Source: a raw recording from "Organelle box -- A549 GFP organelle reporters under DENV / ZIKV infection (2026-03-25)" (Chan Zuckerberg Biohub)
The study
Live A549 human lung adenocarcinoma cells, each well carrying one GFP-tagged organelle marker, were imaged in 3D every 6 h on a spinning-disk confocal under four conditions: two uninfected wells, Dengue virus and Zika virus.

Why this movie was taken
It is one of 9 fields of the Dengue well (C2) with the H2BC21 marker, part of a collection for comparing organelle reporters and label-free cell appearance with and without infection. Nobody chose it for what it shows, and it may be uneventful. Left: GFP-tagged H2BC21, marking chromatin, as a maximum projection that may not span the cells' whole depth (gamma 0.7; brightest parts can saturate). Right: label-free phase, one plane of a volume reconstructed from brightfield, same field. 0.353 µm per pixel. Only 4 frames, at 0, 6, 12 and 18 h after the first; filming began a few hours after virus was added, dose not given. No channel reports which cells are infected. Cells can move, divide or detach unseen between frames; bleaching, drift and focus are uncorrected. Fields of one well may overlap and are not independent replicates.

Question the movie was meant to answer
Do the number, shape, brightness or chromatin pattern of nuclei, and the look of the cells in phase, change over 18 h in a Dengue-exposed well, and if so how?

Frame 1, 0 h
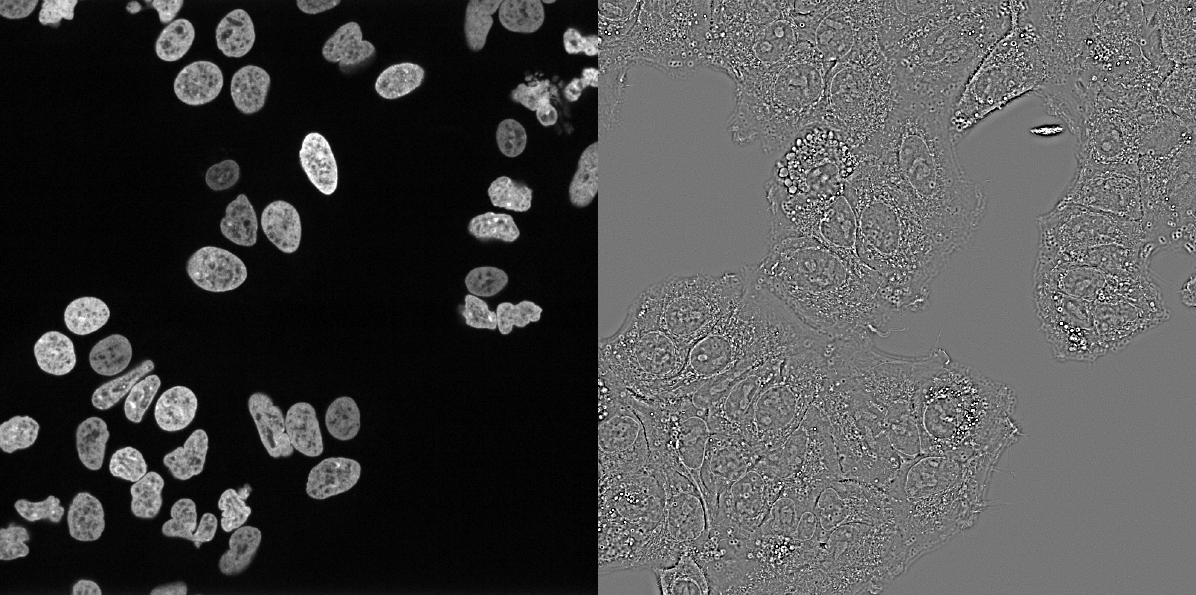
These A549 lung epithelial cells carry GFP-tagged H2BC21, a core histone packed into nucleosomes, so the signal maps where DNA lies and how densely it is compacted. Dengue is an RNA virus that, in other work, replicates on remodelled ER membranes in the cytoplasm. A nuclear change could therefore be indirect, through stress and interferon signalling, altered cycling or death, but also direct: in liver cells Dengue capsid enters the nucleus and binds core histones (PMC3164731). The series asks whether such effects emerge over 18 h.

For now the cells form a cohesive sheet with deep bays of bare substrate, edged by thin, spread margins, leaving room to migrate and grow. About 28% of the field is uncovered. Nearly all nuclei are in interphase: chromatin is finely textured, with dark gaps that include nucleoli, and no clear metaphase or anaphase plates are visible. Many nuclei are smooth ovals, but several are lobed or folded, which is common in aneuploid carcinoma lines. H2BC21 brightness varies between neighbours, probably reflecting reporter expression as well as DNA content and compaction.

Two cells packed with refractile granules or vacuoles around the nucleus have comparatively dim nuclei, suggesting stress or lipid storage. In the crowded lobe of the sheet across the bay, one nucleus is broken into lobes, strands and small beads. Its chromatin is no denser than its neighbours' and its cell lies flat without blebbing, so a malformed nucleus with micronuclei is more likely than apoptosis. With infection unmarked and filming begun after virus addition, neither can be attributed to Dengue.

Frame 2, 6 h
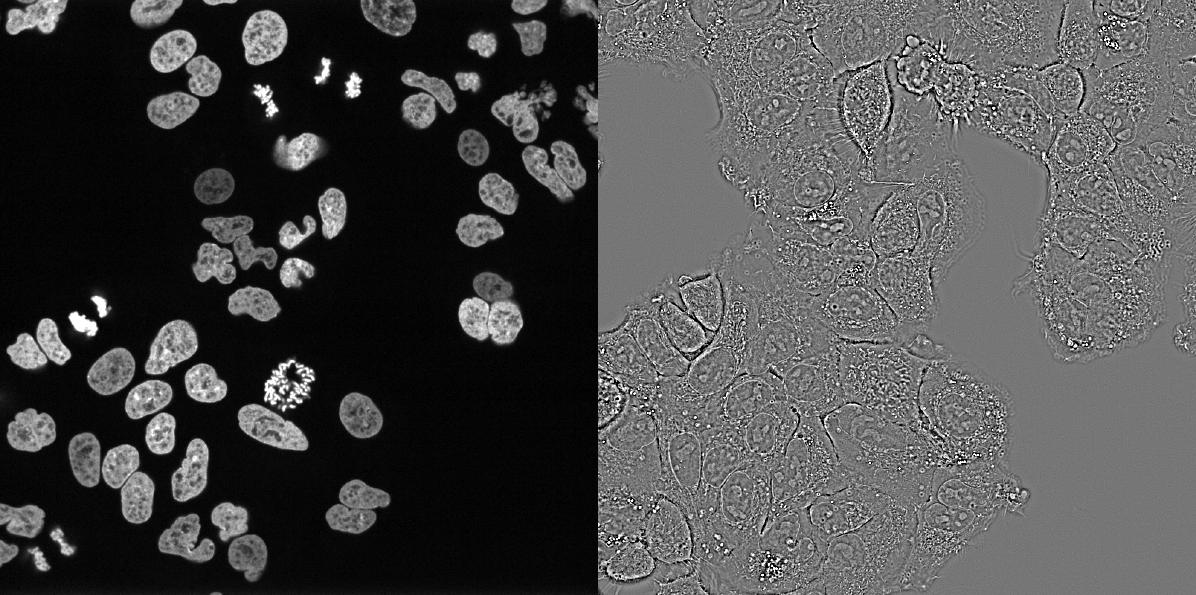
The population has entered a burst of division: at least five cells are in mitosis, where none clearly was at 0 h. One has condensed its DNA into separate chromosomes in an open ring about 25 µm across, typical of prometaphase or metaphase seen down the spindle axis; its cell remains flat. Another has a compact plate in a raised, tapered cell still tethered by fine processes that are probably retraction fibres. Three have paired chromatin masses: one pair sits in two rounded, blebbing cell bodies, and another in two cells already separated by a clear border, so both are in late anaphase, telophase or cytokinesis. Their intense H2BC21 signal mainly reflects compaction rather than new histone. Two small, curved nuclei facing each other are probably recent daughters.

More nuclei are present, and the sheet has spread into its gaps, cutting bare substrate from about 28% to 23% of the field, so growth continues under virus exposure. Medium change or release from confluence could have partly synchronised cycling, though few cells and one snapshot could also give this cluster by chance.

The two dim nuclei probably persist, enlarged (roughly 105 to 145 and 160 to 200 µm²). The larger vacuoles around one have gone, leaving a compact granule cluster beside it, while the other still sits among granules, thinner than before. This argues against irreversible decline. The lobed, beaded nucleus remains in the crowded lobe, its chromatin still finely textured around nucleolar gaps in a flat cell, with no sign of death.

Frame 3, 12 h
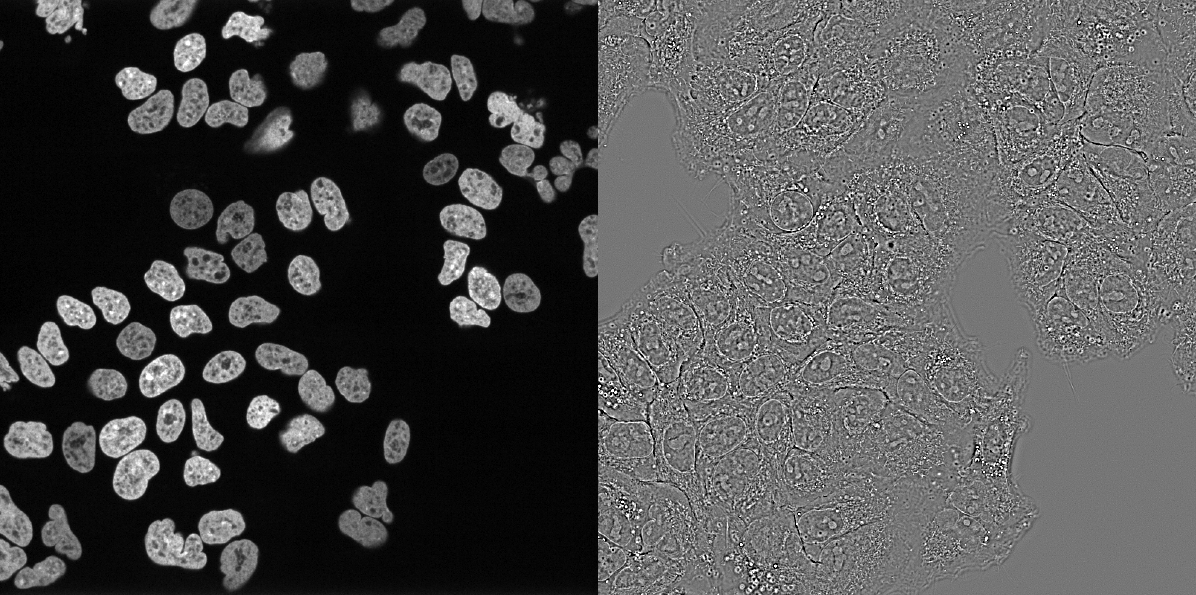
The mitotic burst has resolved into new interphase cells: no condensed chromosomes remain. Where the plate, one late-dividing pair and the ring of chromosomes lay, there are now pairs of decondensed nuclei, probably their daughters. The two small, curved nuclei were probably recent daughters that have since filled out. Nuclei are more numerous, so at least these divisions finished under virus exposure. Six-hour sampling would miss any mitosis lasting about an hour that fell between frames.

The cells have also advanced into open substrate, cutting it to about 16% of the field. The sheet was already continuous above the central bay; its two sides now meet farther down, filling the bay's head and pinching off the rest as a small enclosed gap, probably through both growth and migration. Several lobed nuclei in the central sheet appear rounder, with prominent chromatin-poor holes, probably nucleoli.

The malformed nucleus still sits in the crowded lobe among flat, attached cells, with large nucleolar gaps inside its lobes and small beads beside it. If it is the same nucleus, 12 h of persistence further supports a viable micronucleated cell. Neighbouring nuclei have smooth small lobes joined by thin necks, also suggesting missegregation, common in cancer lines. Nothing here yet points specifically to Dengue.

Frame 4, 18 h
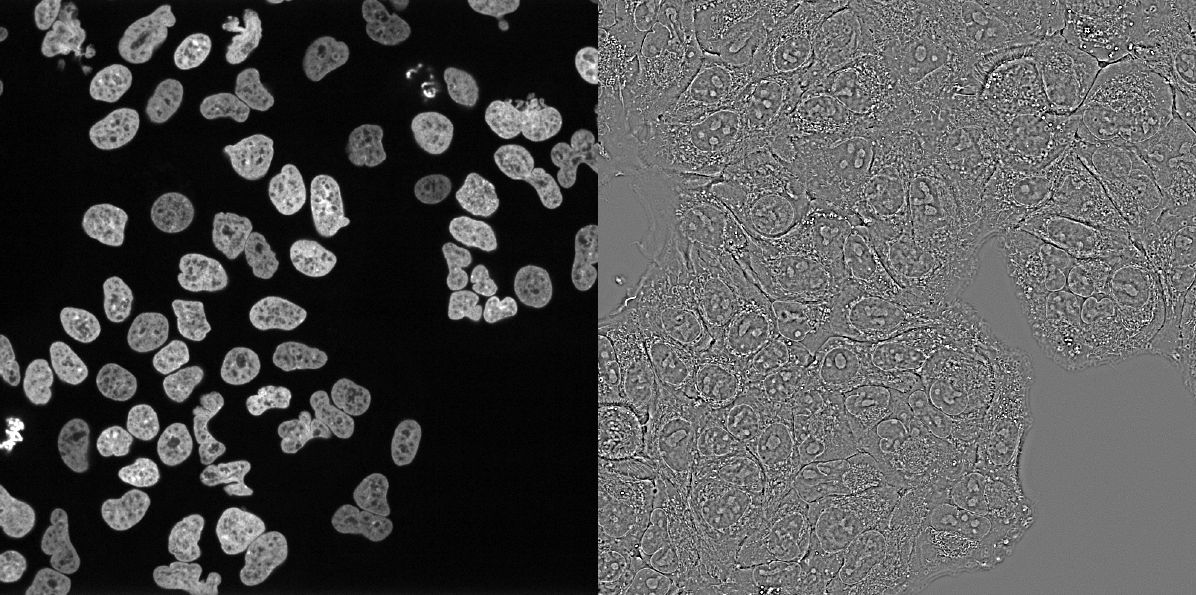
The population is still cycling and filling open substrate. Near the lower left, two large, bright interphase nuclei have each been replaced by a pair of smaller nuclei, most likely daughters of divisions completed between frames. A rounded cell at the left edge holds intensely compacted, irregular chromatin, most consistent with mitosis. The sheet has nearly closed the upper-left gap, and a broad lamella now replaces the ragged process on its right margin; bare substrate is down to about 12% of the field.

Deeply lobed, folded or bent nuclei remain conspicuous, but they form no larger share of the nuclei than before, so crowding or infection has not visibly distorted the population. In the upper-right crowded region, the malformed nucleus now shows two rounded lobes with small buds along one side; its persistence supports a micronucleated, viable cell.

Nearby, a raised, dark-edged cell with fine lateral processes, probably retraction fibres, contains very bright curved strands and a small ring of chromatin. The signal there is only about a third of a typical nucleus, so much of the DNA may lie above the imaged depth. A partly captured mitosis and early apoptotic condensation both fit, and this frame cannot decide between them.

The round, dim nucleus keeps its size and shape, but its H2BC21 signal has risen by roughly a quarter since 12 h, the opposite of decline. No widespread loss, compaction or dimming has emerged by 18 h, and nothing here can be attributed to Dengue.

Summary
A549 cells package their DNA around histones, and tagged H2BC21 shows that chromatin decondensed in interphase and tightly compacted in mitosis. At 0 h, a sheet indented by bare bays held about 50 nuclei, with no clear metaphase or anaphase. At 6 h, at least five cells were in mitosis: one ring of separate chromosomes, one compact plate and three segregated pairs. Some had rounded or drawn up, trailing thin processes that are probably retraction fibres. By 12 h no condensed chromosomes remained, and paired interphase nuclei lay where some divisions had been, so those cells probably completed mitosis and decondensed their DNA. By 18 h, roughly 75 nuclei were visible and another cell was in mitosis. Broad lamellae advanced throughout, cutting bare substrate from about 28% of the field to 23, 16 and 12%, so division and spreading together built the sheet. Bright chromatin strands in one raised cell at 18 h could be an incompletely captured mitosis or early death.

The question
Partly answered. Nuclear number rises across all four frames, though migration into the field contributes to an unknown extent. Interphase chromatin keeps its fine texture and nucleolar gaps, and typical H2BC21 brightness holds steady. The clearest chromatin change is transient mitotic compaction at 6 h; another field of the same well had its mitotic cluster at 12 h, which argues against well-wide synchrony. I see no population-wide dimming, shrinkage or pyknosis. Strongly lobed nuclei made up 3 of 23, 6 of 23, 6 of 37 and 4 of 34 isolated nuclei, so their share did not rise. In phase, the cells become more confluent and the strongly vacuolated appearance of some cells at 0 h fades, incompletely, without widespread rounding or detachment. Three fields from one uninfected well and one from... the two uninfected wells together also gained nuclei (about 1.6–1.8-fold), with mitoses, vacuolated cells with dim nuclei and lobed nuclei; at 18 h strongly lobed nuclei were 18 of 81 there and 26 of 113 in three Dengue fields. No Dengue effect is therefore evident, but infection is unmarked, dose is unknown, the control fields began sparser and only three wells were compared, so a small effect or one confined to a few infected cells is not excluded.

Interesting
1. A malformed nucleus in the upper-right crowded region apparently persists from 0 to 18 h, with lobes, buds and small chromatin bodies; similar nuclei occur in an uninfected well, so Dengue need not be the cause. It may be a viable micronucleated cell. Whether such DNA would trigger cGAS–STING signalling is disputed: micronuclei were weak activators in one reporter study (PMC10837050), and Dengue protease cleaves cGAS (PMC10011430). Persistence: fairly confident; signalling: speculative. Test with lamin, cGAS and viral-antigen staining, and continuous tracking.

2. A small, dim nucleus in a heavily vacuolated cell at 0 h apparently grows from about 105 to 180 µm² by 12 h and becomes rounder as the vacuoles disappear, and its mean H2BC21 signal rises by about two-thirds by 18 h. This may be recovery from stress or lipid or endosomal storage. Identity is moderately certain; the cause is unknown. Test with frequent imaging plus lipid and lysosome dyes.

3. The chromosome-ring cell at 6 h looks flat and spread, whereas other mitotic cells are raised or rounded. Confining mitotic cells flat impairs spindle assembly and division in other work (PMC7423972), and might contribute to lobed nuclei. This is tentative, from one cell. Test by imaging mitosis every few minutes with tubulin and actin markers, scoring daughter-nucleus shape in infected and uninfected wells.

